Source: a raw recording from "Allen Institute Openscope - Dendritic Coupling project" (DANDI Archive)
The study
Awake, head-fixed mice, free to run on a wheel, viewed Gabor-patch sequences and natural movies to which they had been habituated and whose patterns were later violated. It asks whether coupling between apical dendrites and cell bodies of pyramidal neurons depends on how well visual input matches predictions.

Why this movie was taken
It is one of many recordings in the collection, not chosen for what it shows. Female mouse 621602 (Rbp4-Cre;Camk2a-tTA;Ai93, 167 days old), posteromedial visual area; two-photon GCaMP6f in layer 5 pyramidal neurons, brighter when calcium rises with activity. Two planes were recorded simultaneously at 11.2 Hz: left, nominal depth 2 µm, aimed at apical dendrites; right, 295 µm, aimed at cell bodies. A bright cell may ghost at the same spot in the other panel. Gabor sequences (four 0.3 s images, then 0.3 s blank, every 1.5 s) run throughout; pattern-violating ones at 7.9-10.6 s and 34.9-39.1 s. Recorded mean running speed is 0 cm/s throughout. The excerpt covers 0-42.55 s in 160 frames, each averaging 3 raw frames, so fast transients are blunted. Motion-corrected and denoised by the authors; fixed contrast set separately per panel, gamma 0.7. Scale not recorded; orientation may be rotated or mirrored.

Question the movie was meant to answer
Does activity in the dendritic and cell-body planes change over time, and does any change relate to regular or pattern-violating sequences?

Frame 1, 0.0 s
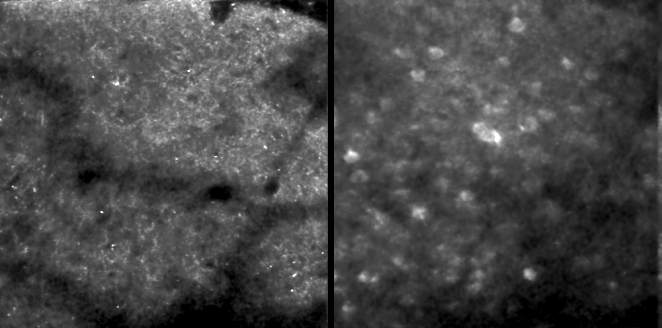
Layer 5 pyramidal neurons of a higher visual area are being sampled at both ends. Their cell bodies lie deep, and each sends an apical dendrite to the brain surface, where it branches into a tuft. From other work, tufts receive much long-range feedback, which may carry predictions, while basal and perisomatic dendrites receive more local and feedforward drive. Back-propagating spikes and dendritic calcium spikes can link the two compartments. The experiment asks whether that link changes when a familiar Gabor sequence is violated.

In the superficial plane, GCaMP6f fills a dense mesh of fine processes and bright puncta, probably tuft branches cut at many angles. The dark branching bands are probably surface vessels, which contain no indicator and shadow the tissue beneath. In the deep plane, scattered somata stand out from hazy neuropil. Several are ring-like, as expected when the indicator is excluded from the nucleus, and the brightest soma abuts a still brighter patch, perhaps a second cell or process.

The mouse is still, and regular sequences are already running. A few somata outshine the rest, but one frame cannot separate recent spiking from high indicator expression, nor match any tuft branch to its soma. This is the baseline for later changes.

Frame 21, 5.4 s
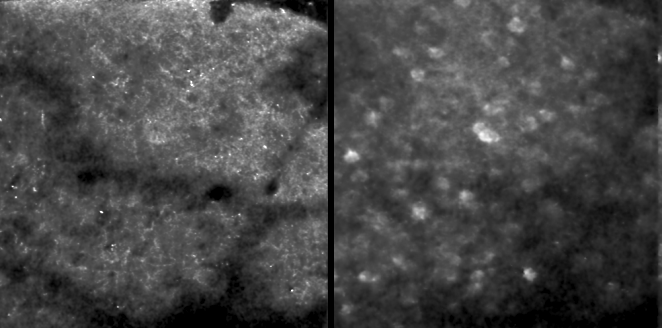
Individual layer 5 neurons are firing sparsely and at different times while the regular sequences continue. The patch touching the brightest soma dims by 0.8 s, so its earlier brightness was largely a calcium transient rather than high expression, and it flares again at 2.9 s. A different part of that cluster flares from 4.0 s, peaks at 4.3 s and has lost about two thirds of its rise by 5.4 s, while the adjoining soma changes much less, suggesting tightly packed cells active independently. Another soma at the field's edge is brightest at 2.9-3.2 s and then fades. Rapid rise followed by slower decay would fit a short spike burst, with calcium then cleared and released from GCaMP6f.

In the tuft plane, one small branch cluster goes quiet together with the bright patch by 0.8 s but stays dim at the patch's 2.9 s flare. Another short segment peaks at 4.5 s, and a third group is bright at 5.4 s. These may be local dendritic calcium events or back-propagated spikes. The 4.5 s segment occupies a different position from the flaring soma, arguing against ghosting, but it rises later than that soma, which fits poorly with invasion of its own fast dendrites. No population-wide response to the sequences is evident.

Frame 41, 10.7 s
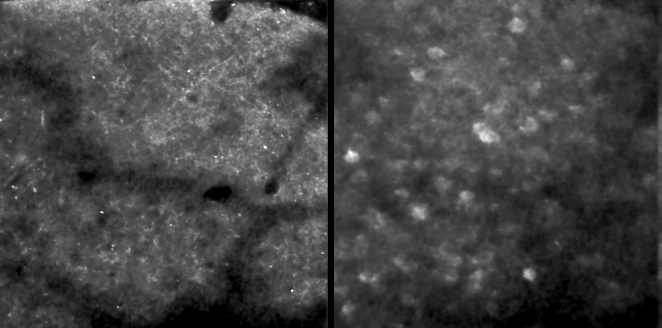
Layer 5 neurons keep firing in brief, separate bursts through the pattern-violating sequences, with no shared surge. One soma in the bright central cluster flares strongly at 8.0 s while its neighbour changes little, and about half of its calcium signal is gone by 8.6 s, fitting a short spike burst. A spot beside a nearby soma brightens at 8.8 s, perhaps a small process. A previously dim soma below the cluster then flares at 9.1 s, peaks at 9.4 s and is largely recovered by 9.9 s. One edge of the cluster peaks at 9.6 s and another soma or proximal dendrite at 9.9 s; both subside by 10.7 s.

In the published design only the fourth image is replaced [PMC10860604], here at about 8.8 s and 10.3 s. The 8.0 s flare therefore precedes the first unexpected image, while the 9.1 s burst starts in the blank just after it. That timing suits a violation response, but there is no matching burst after the second replaced image, so one occurrence leaves it unproven.

In the tuft plane, the branch group active at 5.4 s quiets by 6.2 s, and puncta along one line light up at 9.6 s and fade by 10.2 s, probably one branch. They appear with the cluster's edge, but nothing else links them. Slower changes in vessel outlines and faint cells probably reflect slight tissue shift through focus.

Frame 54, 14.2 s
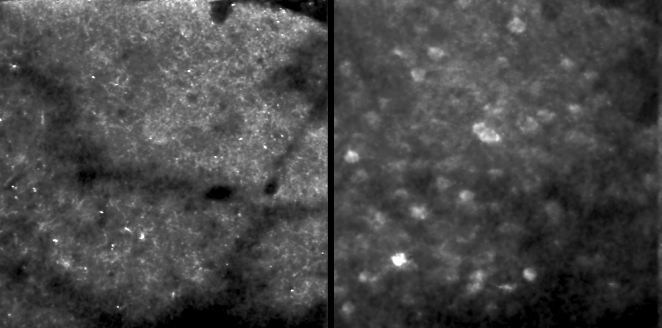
Regular sequences have resumed, and layer 5 neurons still fire in scattered bursts. One member of the central cluster flares at 11.8 s together with the spot beside its neighbouring soma, which also lit at 8.8 s. A different soma peaks at 12.3 s and is near baseline by 13.1 s.

The tufts change little until 13.9 s, when several separate segments begin to light up; by 14.2 s they peak and a previously dim soma becomes the brightest in the plane. At 13.9 s most of these segments have already reached about half or more of their peak, while the soma is at no more than a quarter of its own. A tuft calcium event that helped drive the burst could explain this order, but so could a burst back-propagating into dendrites that simply report calcium faster than the soma. The timing makes this the best coupling candidate so far, but it does not show that segments and soma belong to one neuron. The fuzzy superficial patch directly matching the soma's position is probably a ghost; it rises with the soma, unlike the sharper segments elsewhere.

This event falls 3.3 s after the violating block, so it gives no evidence of a violation response.

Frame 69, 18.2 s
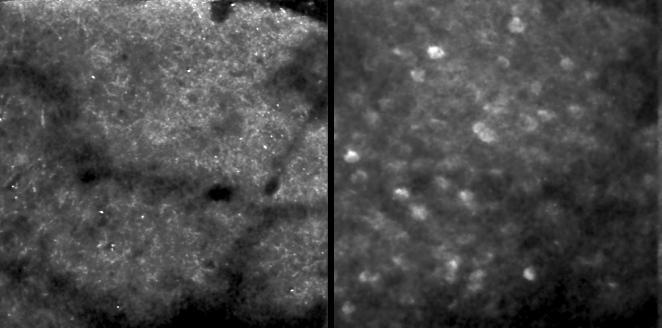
The strong 14.2 s burst ends quickly, and layer 5 neurons return to sparse firing. That soma loses most of its calcium signal by 15.0 s, then fades slowly to near baseline by 17.7 s. The tuft segments that lit with it are already dim by 14.7 s, as is a thin process in the deep plane. Their joint loss fits one brief event, and thin dendrites generally clear calcium faster than somata, but shared timing still does not prove one neuron.

Single somata then flare at 15.5 s and, in another cell, at 16.1-16.3 s, each losing more than half of its rise within about 0.3 s of its peak. At 18.2 s three widely separated somata brighten together, perhaps through shared input or by chance. The tufts show nothing comparable: one small segment lights up with the trio, away from any of the three matching positions. From other work in visual cortex, around 40% of somatic calcium events fail to reach the tuft [PMC6974354], so weak bursts may not invade it; alternatively, these cells' tufts may lie outside the field.

All this occurs during regular sequences, at varying points in the 1.5 s cycle, so near-synchrony does not require a violation.

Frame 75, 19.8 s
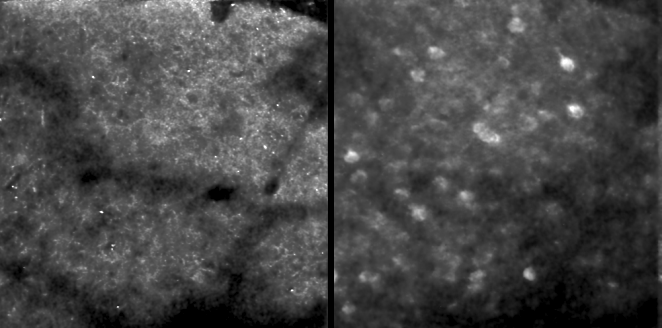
Layer 5 neurons hand activity from one small group to another, with a quiet gap between. Of the three somata that brightened at 18.2 s, two climb much further and peak at 18.5 s, while the third barely rises more and is the first to clear, by 18.7 s. All three have lost most of their calcium by 19.0-19.3 s, consistent with short bursts rather than sustained firing.

At 19.8 s two other somata flare abruptly, and one end of the central cluster brightens modestly. One of the flaring cells shows a short attached process, probably a proximal dendrite whose calcium rose with its soma.

In the tuft plane, a short segment lights up at 18.7 s, peaks at 19.0 s and is fading at 19.3 s. It peaks as the earlier somata decline, so it fits poorly with back-propagation from them. In visual cortical layer 5 neurons, almost all tuft events also appear in the soma and branch-specific ones are rare [PMC6974354], so a neuron with its soma out of view is the likelier source, though a local dendritic event is possible. No clear tuft surge accompanies the 19.8 s flares.

Both groups start near the blank between regular sequences, but two occurrences in different cells do not establish stimulus locking.

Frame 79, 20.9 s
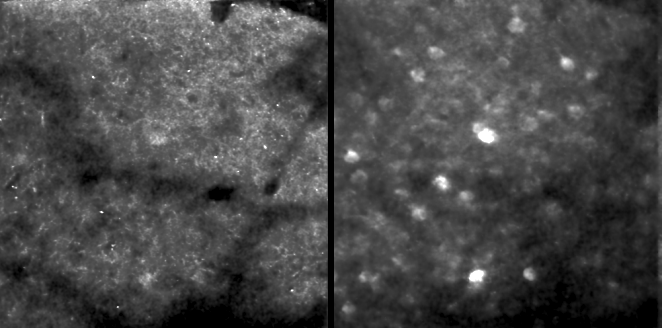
Three separated layer 5 neurons fire almost together, making this one of the stronger co-active events so far. One member of the central cluster, a soma between it and the lower field, and a third farther away all jump by 20.6 s and stay bright at 20.9 s; the third had begun to rise slightly at 20.3 s. The touching cluster cell changes little, again indicating separate activity. Shared input could recruit all three, but chance remains possible. Meanwhile the 19.8 s pair diverges after both peak at 20.1 s: the cell with the attached process still holds most of its signal at 20.3 s and decays slowly, while its partner has lost about half by 20.3 s and two thirds by 20.6 s, probably reflecting a shorter burst.

The tuft plane gains only two notable soft patches, at positions matching two of these somata, so they are probably ghosts, not tuft activation.

This trio fires mid-sequence, around the third image, unlike the previous two groups, which started near the blank. The population therefore has no common preferred phase here, although individual cells could prefer different images.

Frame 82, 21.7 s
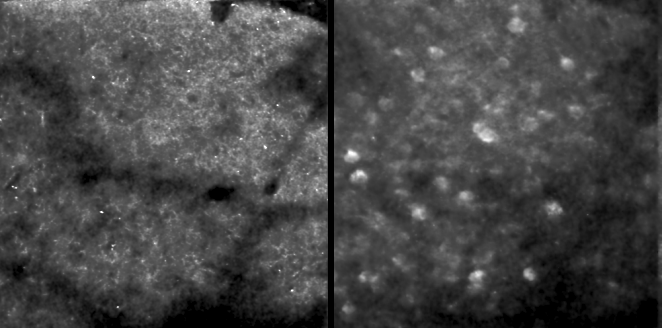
The 20.9 s trio stops firing, and two other layer 5 neurons take over. All three somata are dimmer by 21.1 s. The one between the central cluster and the lower field is nearly back to baseline by 21.4 s, while the cluster member and the far cell fade over a longer time, perhaps because their bursts were stronger. The ring-like outlines of the latter two re-emerge as their calcium falls. Near the field's edge, one soma begins to brighten at 21.4 s and is clearly active at 21.7 s; a faint soma on the opposite side follows with most of its rise by 21.7 s.

The soft patches in the tuft plane fade along with the trio, as ghosts would, and no clear tuft event accompanies the new pair. This again offers no visible sign of tuft-soma coupling.

The pair rises around the start of the next regular sequence. Onset drive is possible, but the trio fired mid-sequence, so the handover fits sparse, mixed timing equally well.

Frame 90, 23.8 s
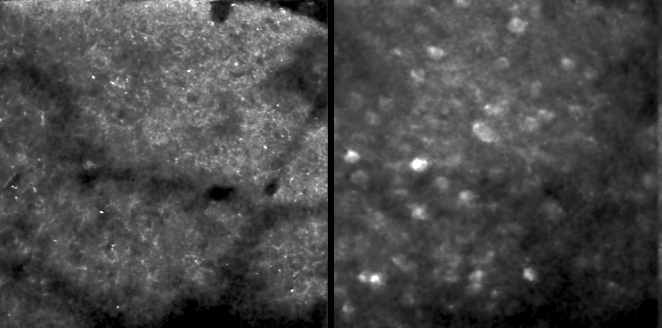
Layer 5 activity drops to a near-quiet gap, then returns in different cells. The pair active at 21.7 s has lost much of its calcium by 21.9 s and is close to baseline by 22.7 s, while a soma cut by the field's edge is bright at 21.9-22.5 s and has lost most of its signal by 23.0 s. A central soma, the one that burst at 9.1-9.4 s, then begins rising at 23.5 s and by 23.8 s becomes the brightest in the plane, joined by one member of a lower pair whose touching neighbour stays nearly unchanged.

In the tuft plane, a short group of segments lights up at 23.8 s. No active soma lies at the matching position, so it is not a ghost, unlike the faint patch mirroring the central soma. This is a second coupling candidate after 14.2 s, but a weak one: the group stayed dim when the central soma burst at 9.1-9.4 s, and its neighbouring segments were bright at 0.0 s while that soma was quiet. Invasion on only some bursts, another neuron's tuft or a local dendritic event all remain possible.

The central soma's new burst falls late in a regular sequence, around its third and fourth images. It therefore does not need a violation to fire, which weakens a violation reading of its 9.1 s burst.

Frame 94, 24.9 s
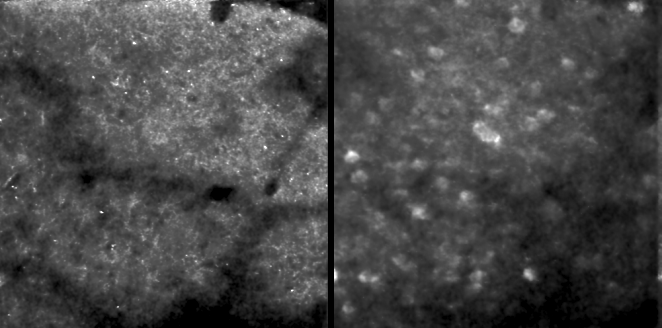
Layer 5 neurons end one set of bursts and begin another, again without a population surge. The bright central soma holds its calcium through 24.1 s, drops sharply by 24.4 s and is near baseline by 24.9 s, while the lower pair's active member falls earlier. A small soma or process just above the central cluster flares at 24.1 s and has mostly faded by 24.6 s. A soma in a far corner then appears at 24.6 s and strengthens, one end of the cluster brightens gradually from 24.4 s, and a cell cut by the field's edge lights up at 24.9 s.

The tuft segments lit at 23.8 s stay bright at 24.1 s and dim from 24.4 s, as the central soma does. Adjoining segments then brighten and peak at 24.9 s together with the end of the cluster, and another small segment some distance away rises over 24.1-24.9 s. These adjoining segments and that end of the cluster were also bright together at 0.0 s and dimmed together, so this pairing has now occurred twice, which favours a shared neuron or shared input. Against a fixed link, the segments stayed dim when the same end flared at 2.9 s and 9.6 s.

The brief flare falls near the blank and the later rises early in the next regular sequence, so firing remains spread across the cycle.

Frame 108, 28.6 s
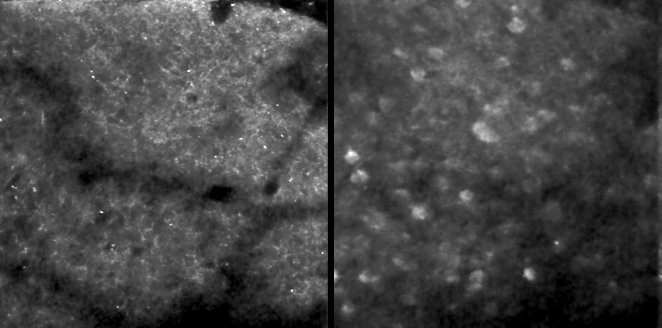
Layer 5 neurons end their scattered bursts, fall nearly silent, then resume in other cells. By 25.4 s the corner soma and the active end of the central cluster have dimmed. The cluster's opposite end flares instead, together with one member of the lower pair, and both lose most of their calcium by 26.2 s. No clear new somatic burst appears from then through 27.3 s, although almost a whole regular sequence passes, so these images do not reliably recruit the visible cells.

At 28.1 s a soma cut by the field's edge lights up, as does a spot too small for a soma, perhaps a dendrite in cross-section. Both are weaker by 28.6 s, when a ring-like soma brightens beside its persistently bright neighbour.

In the tuft plane, a branch group bright at 24.9 s fades by 26.2 s, and a short row of puncta strengthens at 28.6 s, probably a local dendritic event or one invaded branch. Its timing alone cannot link it to the ring-like soma.

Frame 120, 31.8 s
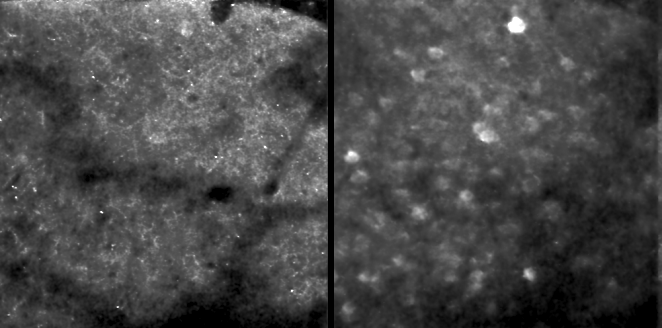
Layer 5 neurons stay sparse, then one cell's burst makes it the brightest soma in the plane. The ring-like soma that brightened by 28.6 s first loses about half of its rise, then surges far higher at 29.4 s and is near baseline by 30.2 s, so a second, stronger bout of spikes probably followed the first, while its touching-distance neighbour stayed steady. After a quiet spell, another soma flares at 31.3 s and has largely recovered by 31.8 s, when a moderately bright soma elsewhere abruptly outshines the rest.

In the tuft plane, the row of puncta strengthens slowly to a peak at 29.4-29.7 s and outlasts the ring-like soma. It looks like one long dendrite, but its gradual rise, begun before the surge, fits poorly with simple invasion by that burst. A small spot lights up at 31.0-31.3 s away from the matching position of the active soma, so it is probably a dendritic event rather than a ghost. At 31.8 s the soft patch mirroring the brightest soma is probably a ghost, but several short segments some distance away also brighten. One is already rising at 31.6 s, before the soma has clearly moved. They make a third coupling candidate, with tuft and soma perhaps active together; coincident activity in other neurons fits equally well.

These bursts span mid-sequence to the blank, still without violations.

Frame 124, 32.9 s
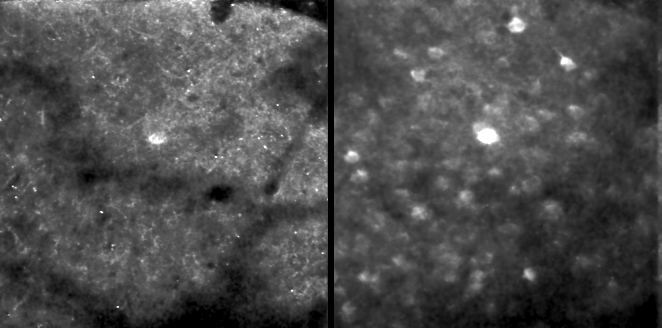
Layer 5 neurons pass activity from one strong burster to another while regular sequences continue. The soma that surged at 31.8 s stays bright through 32.4 s and dims from 32.6 s, suggesting spiking continued briefly before its calcium began to clear. The cell with the attached process starts rising at 32.4 s and is strongly active by 32.6 s, when one member of the central cluster abruptly flares. Its touching neighbour changes little, and a few faint somata brighten slightly by 32.9 s.

In the tuft plane, the segments lit at 31.6-31.8 s have mostly faded by 32.1 s, while that soma is still near its peak. Faster dendritic clearance could explain this, so the coupling candidate survives without being strengthened. The new superficial patch matches the cluster cell's position and is probably its ghost; its growth to 32.9 s suggests somatic calcium is still rising.

The cluster cell flares around the third image, as a member did at 20.6 s, but cluster firing at other phases leaves image preference unproven.

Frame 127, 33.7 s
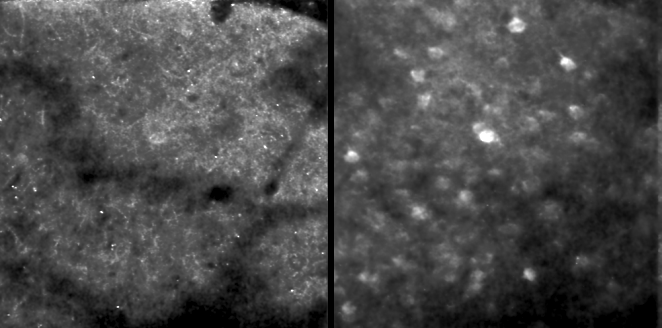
At least ten separated layer 5 neurons brighten together, the broadest co-activation so far, while the strong bursters wind down. Faint rises begin at 32.9 s, and by 33.2 s two neighbouring somata on one side of the central cluster, small somata or processes below it, a previously faint soma in the lower field, the ring-like soma and several others are all active; most have dimmed by 33.7 s. One soma on the cluster's opposite side goes on to peak at 33.5 s and is the strongest of the group. The hazy neuropil brightens at the same time, which suggests that out-of-focus cells and processes take part too. Most of the signals are small and short, fitting a few spikes per cell. Common input is more likely here than chance overlap, although nothing in the plane identifies its source. The bright cluster member and the cell with the attached process fade more gradually, as expected when larger calcium loads are cleared.

In the tuft plane, the soft patch fades with the cluster cell, supporting a ghost, and at most a couple of small puncta light up with the new group. This many weakly active cells without a tuft surge fits poor invasion of the tuft by few spikes.

The group rises through the fourth image and the blank, roughly where groups began at 18.2 s and 19.8 s. A late-image or offset response is possible, but firing at other phases weakens any population-wide rule. Violations have not yet resumed.

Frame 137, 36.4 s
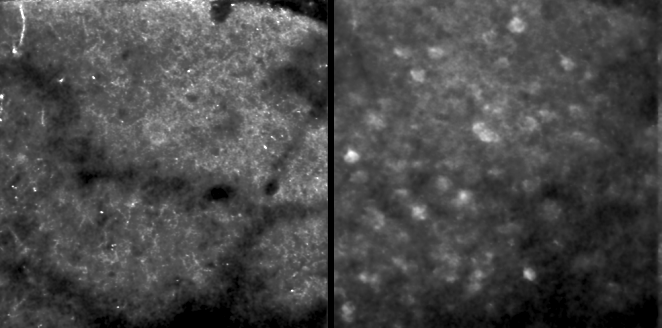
Layer 5 neurons end the regular sequences with a strong shared burst, then become mostly quiet at the cell-body level as violations begin. By 34.0-34.3 s at least six widely separated somata flare, the strongest in a field corner; it stays bright through 34.8 s while the others decay. Several curved tuft segments rise with it at 34.0 s, are bright at 34.3-34.5 s and mostly gone by 34.8 s, before the corner soma clears. This makes a strong coupling candidate with faster dendritic clearance, although the other somata rise at the same moment and the segment near the corner soma's matching position may include ghost signal. The violating block starts only at 34.9 s.

Within the block, one soma that had stayed near baseline since 0 s flares at 35.6 s, around the third image and so before the first replaced one. Then a long tuft branch and several nearby puncta light up at 36.1 s and peak at 36.4 s, with at most faint somatic changes. They begin in the blank straight after the first replaced image of this block. A dendritic response to the unexpected image is therefore possible, but this branch was silent through the earlier violating sequences, so one occurrence may be chance. A soma outside the field is a likely source, since tuft events without a somatic one are rare in visual cortical layer 5 neurons [PMC6974354].

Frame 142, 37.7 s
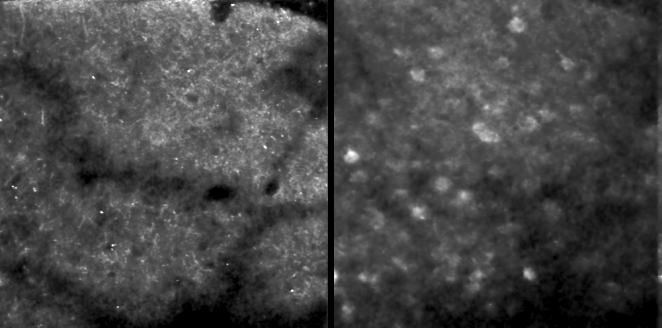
The tuft event that began at 36.1 s proves brief, and the violating sequence that follows produces only weak, isolated activity in layer 5 cell bodies. By 36.7 s the long tuft branch has lost about half or more of its signal and its accompanying puncta have dimmed; by 36.9 s they are close to background. Their joint, fast decline fits one short calcium event spreading through connected branches. No strong somatic burst follows, so a soma outside the field or a dendritic event remains likely. The branch does not light up again after this sequence's own replaced image, which weakens a repeatable response to violations.

Most somata then hold steady until one below and to the side of the central cluster brightens modestly by 37.5 s and stays bright at 37.7 s, probably after a few spikes. A partly visible cell at the field's edge also lights up by 37.5 s; its copy at the opposite edge is probably an alignment artefact. No tuft event clearly accompanies either.

Both rise around the fourth image, which in the published design is the one replaced [PMC10860604]. A response to the unexpected image is possible, but one weak rise and one edge cell that also fired during regular sequences cannot separate it from the sparse firing already seen.

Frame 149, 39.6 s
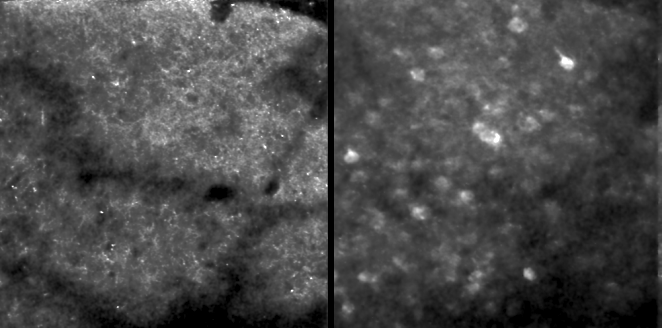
Layer 5 neurons stay sparse through the last violating sequence, then two cells fire strongly as regular sequences return. At 38.3 s a soma below the central cluster brightens, as does a thin process above it; the process is fading by 38.5 s while the soma is still bright, and both are near baseline by 39.1 s, consistent with faster clearance in a thin process.

One end of the cluster begins rising at 39.3 s, in the blank, and by 39.6 s has flared alongside the cell with the attached process, which was still at baseline at 39.3 s. The same pair was co-active at 19.8 s, and this cell fired with another cluster member at 32.6 s, all during regular sequences. Shared input is therefore plausible, and a violation is not needed.

In the tuft plane, a few short segments light up at 39.3-39.6 s, away from positions matching either soma, so they are not ghosts. Two of them were also bright with the same end of the cluster at 24.4-24.9 s, and one of these at 0.0 s. This is the best repeated coupling candidate, although equally bright flares of that end at 2.9 s and 9.6 s left these segments dim. The cluster's rise after the replaced fourth image could be a delayed response, but the second flare fits the new sequence's onset equally well.

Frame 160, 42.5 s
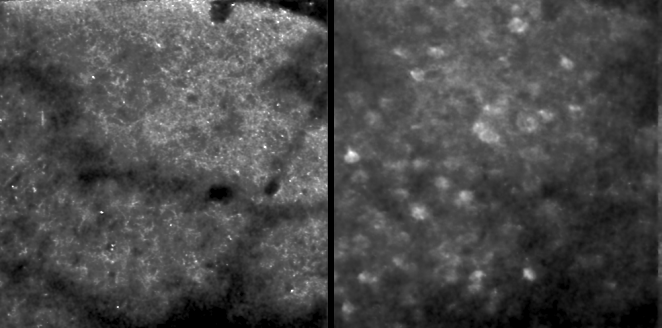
Layer 5 neurons answer the return of regular sequences with staggered bursts, then fall quiet. A spot just above the central cluster brightens from 39.9 s, and by 40.1 s, around the third image, a lower-field soma flares beside its touching neighbour. The central soma that burst at 9.1 s and 23.8 s fires again at 40.4 s, around the fourth image, and is still bright in the blank at 40.7 s, when a few others join. Most of these signals have faded by 41.2 s. Two more somata then burst in turn, one peaking at 41.5 s and a member of the 20.6 s trio at 41.7 s, and no strong somatic burst remains at 42.5 s.

In the tufts, several short segments are bright at 40.1-40.4 s and largely dim by 40.9 s, while the lower soma still glows. Faster dendritic clearance after back-propagation would fit, but so would separate dendritic events. Two small segments light up again at 42.3 s without a matching somatic burst.

Across the movie both compartments change constantly, yet sparsely. Neither shows a consistent response to violations: clear somatic rises come at about 1.2 per second in violating sequences and 1.8 per second in regular ones, a difference that chance timing easily produces, and most coupling candidates arise during regular sequences. With two violating blocks and no traced cells, this leaves prediction-dependent coupling untested rather than excluded.

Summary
Layer 5 pyramidal neurons integrate inputs to the cell body and apical tuft. Back-propagating spikes and dendritic calcium spikes can couple these compartments, and GCaMP6f reports the resulting calcium rises. In this stationary mouse, the cell bodies fired sparse, brief bursts that passed among changing small groups, separated by near-quiet gaps (26.2-27.3 s). Three somata brightened together at 18.2 s and another three at 20.6 s. Strong bursts in single cells came at 14.2, 23.8 and 31.8 s. The broadest co-activation was in the last regular sequences before the second violating block: at least ten somata at 32.9-33.5 s and six at 34.0-34.3 s. Most calcium signals fell within about a second.

The tufts produced small, local events. Some coincided with strong somatic bursts (14.2, 23.8, 31.8, 34.3 and 39.6 s), so coupling is plausible, but at 14.2 and 31.8 s tuft segments were rising before the soma was clearly active. Others, notably the long branch at 36.1-36.4 s, had no comparable visible somatic flare. By 42.5 s, firing had subsided and most somata resembled their 0 s state, showing fluctuation around a stable baseline rather than progressive change.

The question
Partly answered. Activity clearly changes in both planes: compare the somata at 0, 18.2, 24.9, 33.2 and 42.5 s, and the tufts at 14.2, 34.3 and 36.4 s. A relation to the sequences is not established. Clear rises had no preferred phase in the 1.5 s cycle. They came at about 1.2 per second in violating and 1.8 per second in regular sequences for somata, and at 1.5 and 1.6 per second for tufts; chance timing easily produces such differences. Two other excerpts, one from this mouse and one from another, also showed no clear difference. If the fourth image is the one replaced, as in the published design [PMC10860604], a soma burst at 9.1 s, the tuft branch at 36.1 s and a soma at 37.5 s follow or overlap replaced images, whereas the 8.0 and 35.6 s flares precede them. The 9.1 s soma also burst in regular sequences (23.8, 40.4 s), and the branch lit after only one of five replaced images. Two short blocks, three-frame averaging, ghosting and untraced dendrites prevent a test of prediction-dependent coupling. An effect is neither shown nor excluded.

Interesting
1. One member of the central cluster often flares while its touching neighbour barely changes (8.0, 20.6, 32.6 s). Adjacent layer 5 cells may receive different inputs or belong to different projection types. Confidence in the independence is fairly high, but its cause is unknown. Test with neuropil-corrected traces and retrograde labelling.

2. One small tuft branch was bright with the same end of the central cluster at 0.0, 24.9 and 39.6 s, far from its matching position, but stayed dim at equally strong flares (2.9, 9.6 s). One neuron whose bursts reach its tuft only sometimes would fit: in visual cortex around 40% of somatic events fail to reach the tuft [PMC6974354]. Confidence is low to moderate, because the pair was picked from many. Test over the full session with time-shifted controls, then trace the dendrite.

3. The cell with the attached process was co-active with that end at 19.8 and 39.6 s, and with another cluster member at 32.6 s. They may share input or tuning. Confidence is low. Test against time-shuffled traces, with and without stimuli.

4. A long tuft branch and nearby puncta lit up at 36.1 s, just after a replaced image, and faded by 36.9 s without a comparable somatic flare. Invasion from a soma outside the field is likelier than a local dendritic spike, since tuft-only events are rare in visual cortical layer 5 neurons [PMC6974354]. Confidence in the event is high; confidence in a local origin or a violation response is low. Test by sparse labelling and fast imaging of the traced tuft, trunk and soma over many violations, then blocking NMDA receptors locally at the tuft.

